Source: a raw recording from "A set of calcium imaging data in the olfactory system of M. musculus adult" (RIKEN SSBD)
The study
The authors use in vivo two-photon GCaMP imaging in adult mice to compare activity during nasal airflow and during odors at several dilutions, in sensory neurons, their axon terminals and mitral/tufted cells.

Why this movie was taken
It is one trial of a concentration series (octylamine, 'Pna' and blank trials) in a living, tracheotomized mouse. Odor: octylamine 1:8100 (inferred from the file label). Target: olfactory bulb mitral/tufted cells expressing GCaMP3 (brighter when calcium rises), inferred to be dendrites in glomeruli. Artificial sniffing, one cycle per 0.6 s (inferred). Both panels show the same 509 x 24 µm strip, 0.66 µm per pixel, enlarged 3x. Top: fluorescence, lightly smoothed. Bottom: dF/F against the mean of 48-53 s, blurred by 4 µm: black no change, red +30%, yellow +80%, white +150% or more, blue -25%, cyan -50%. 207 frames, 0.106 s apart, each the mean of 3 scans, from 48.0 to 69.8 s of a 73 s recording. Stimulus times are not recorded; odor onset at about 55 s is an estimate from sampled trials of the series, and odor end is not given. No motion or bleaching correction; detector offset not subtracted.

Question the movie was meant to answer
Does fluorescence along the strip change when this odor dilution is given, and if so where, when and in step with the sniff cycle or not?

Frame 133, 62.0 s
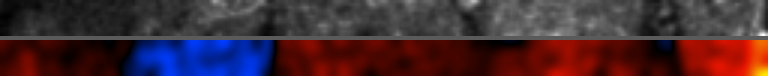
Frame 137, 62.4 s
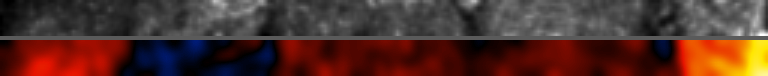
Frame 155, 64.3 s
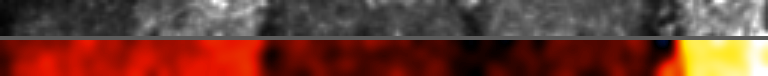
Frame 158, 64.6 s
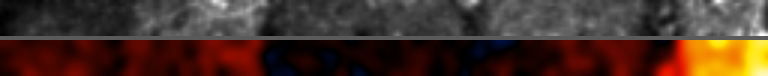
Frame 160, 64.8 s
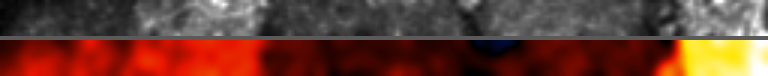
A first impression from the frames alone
Two glomeruli that answer the odor alike part ways afterwards: one builds a second, larger sniff-locked response while the other fades. Seen: both domains are excited in the same frame at 55.1 s, settle to similar sniff bursts and collapse together by 62.2 s. From 62.3 s the far-end tufts burst again, growing over several sniffs to about 100% at 64.3-66 s. That is well above their late-odor bursts (about 40-65%), and they are still at 50-70% at 69.8 s. The dim domain reaches only about 25-32% and returns to baseline. The later pattern across glomeruli is therefore not a scaled copy of the odor pattern. Inference: plain residual odor should re-excite both in rough proportion, so the far-end receptor may recover from adaptation, keep odor longer or after-discharge, or the circuit may produce an off-response there. A second or contaminating stimulus is also possible because stimulus times are not recorded.

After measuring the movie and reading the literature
One glomerulus answers octylamine again after it ends
In both octylamine recordings from one mouse, one spot in the olfactory bulb dipped and then fired again with each sniff after the smell had apparently ended, while another spot that had answered the smell about as well stayed quiet; the cause is not known.

What decides the cause is missing: no odor trace, no stimulus log, no imaging of the sensory axons, no weak-dose trials, one mouse, one trial per condition. What follows separates what is seen from what is guessed.

Seen. Two patches of mitral/tufted dendrites, about 400 µm apart, answer octylamine 1:8100 alike. Both rise in frame 68, settle into sniff-locked bursts (late peaks 0.76 far, 0.58 dim) and fall together at about 62 s. The far patch then bursts again, growing over several sniffs from 0.63 to 1.08 and still reaching 0.79 at 69.3 s; the dim patch reaches 0.33 and returns to baseline. In raw change, the far patch at 64-66 s is 1.55 times its late-odor level, the dim patch 0.34 times. The second response does not exceed the first peak, 1.45. A third, bright patch swings from -0.20 to +0.34.

The split occurs in 2 of 2 octylamine movies. At 1:300 it is later and smaller (far 0.51, then 0.79 of late odor; dim 0.09, then 0.12), so 'larger than during odor' holds in 1 of 2. The far patch is not re-excited in 2 of 2 Pna trials, although Pna drives it harder; Pna cannot test the split because it does not excite the dim patch. The blank shows only +0.07. Motion is at most 0.3 pixel, and the far patch lights up with its onset pattern (r=0.90), so an optical artefact is unlikely. Averaging three scans cannot make a seven-second rise in one patch.

Untested. I favour, at about 40%, a weak octylamine tail read by a glomerulus that is recovering from adaptation or inhibition. Sniff-locking, absence after Pna and the later rise at higher dose fit. Several of my measurements go against it: more odor did not hold the dim patch up longer; the two doses give no sign that the dim patch is less sensitive; and the later sniff phase (126 ms) is smaller at 1:300 (51 ms) and has a counterpart after Pna in the bright patch. A circuit off-response, at about 35%, is nearly as likely. The first reader's statement that residual odor should excite both in proportion is not secure either, since sensitivities at low dose are unknown. A second delivery cannot be excluded, but the small step in the mid patch at 62 s also occurs in Pna trials and looks like ordinary offset.

Nearest print: PMC13066794 reports lasting, mostly inverted post-odor patterns in mitral/tufted glomeruli. What remains is the dip and regrowth in a glomerulus that the odor had excited. The source paper could not be opened.

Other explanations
1. Circuit off-response or release from inhibition (about 35%). For: in the main movie the bright domain goes from suppressed to +0.34; at 1:300 another domain (x 490-580) climbs from 60 s to about +0.8 and outlasts the odor with weak sniff modulation; Pna far shows none, so it would have to be odor-specific circuitry. Against: the far domain was excited, not suppressed, by the odor. Axon-terminal imaging not available.
2. Recovery from adaptation with no odor left (about 5%): should return to baseline, not to +100%, unless airflow drive is enhanced.
3. Second delivery, valve error or contamination at about 62 s (about 12%). For: no log. Against: the dim domain, equally driven by the first delivery, peaks at 0.33; the split recurs at 1:300. The small mid-domain step at 61.5-62 s also appears in both Pna trials, so it looks like ordinary odor offset and is no evidence for a second delivery.
4. Pressure or flow change at valve switching (about 5%). For: blank far +0.07 from about 62 s. Against: 8 times smaller in raw change (0.035 against 0.275) and about 12 times in dF/F; no such rise after Pna.
5. Focus, motion, bleaching, display (about 3%): in-plane motion, scaling and saturation tested; a uniform axial shift is argued against by texture only.

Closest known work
NEAREST: PMC13066794 (opened): mouse mitral/tufted glomeruli, GCaMP6f, 5 s odors; odor-specific post-odor activity for tens of seconds; ON and OFF patterns nearly exclusive and anticorrelated; authors suggest release of inhibition. Same: a lasting post-odor pattern that is not a copy of the odor pattern. Left as new: a dip and sniff-locked regrowth in a glomerulus that was itself excited by the odor, in 2 of 2 octylamine movies. Patterns late in odor and after it: r=0.69 in the main movie, 0.03 at 1:300, so only the main movie departs clearly from anticorrelation or independence.
PMC6768483 (opened): glomeruli in the lateral bulb respond after odor removal, mainly at low concentration, linked to vacuum and pressure; not seen in dorsal bulb. Differs: blank here gives little.
PMC8059884 (opened): glutamate input to mitral/tufted glomeruli includes prolonged increases after offset, differing between glomeruli for one odor; no dip-and-regrow in the passages read.
PMC3578271 (opened): OFF responses in juxtaglomerular neurons.
PMC4585128 (opened): adaptation after 30 s odor, recovery over minutes.
PMC3610170 (opened): apparent offset responses can come from sniff bursts; the rhythm is steady here.
PMC7335155, PMC4219419 (opened): nothing on this found.
PMC3761593 (Patterson et al. 2013; title): not openable, a lead only.

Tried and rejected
Rejected with a test: in-plane motion, saturation, colour-scale and constant-offset distortion; a changed sniff rate (1.67 Hz in all five movies; sniff depth is not recorded); a general rebound after strong activation of far (Pna 0 of 2). Weakened by my own numbers: that the dim glomerulus is less sensitive, and that the later sniff phase shows weak odor. Not possible: other dilutions, odor trace, axon terminals.
Processing: each frame averages 3 scans, about 5.6 frames per sniff; this blurs single sniffs, and the phase values (about one frame) rest on fits over several sniffs. It cannot create a rise lasting over 7 s in one domain. The baseline window (48-53 s) and undecoded offset affect dF/F size; raw-change ratios agree. The excerpt stops at 69.8 of 73 s, so the end of the response is unseen, at 1:300 while still rising. The narrow single-plane strip cannot exclude a uniform axial shift, though texture argues against it.

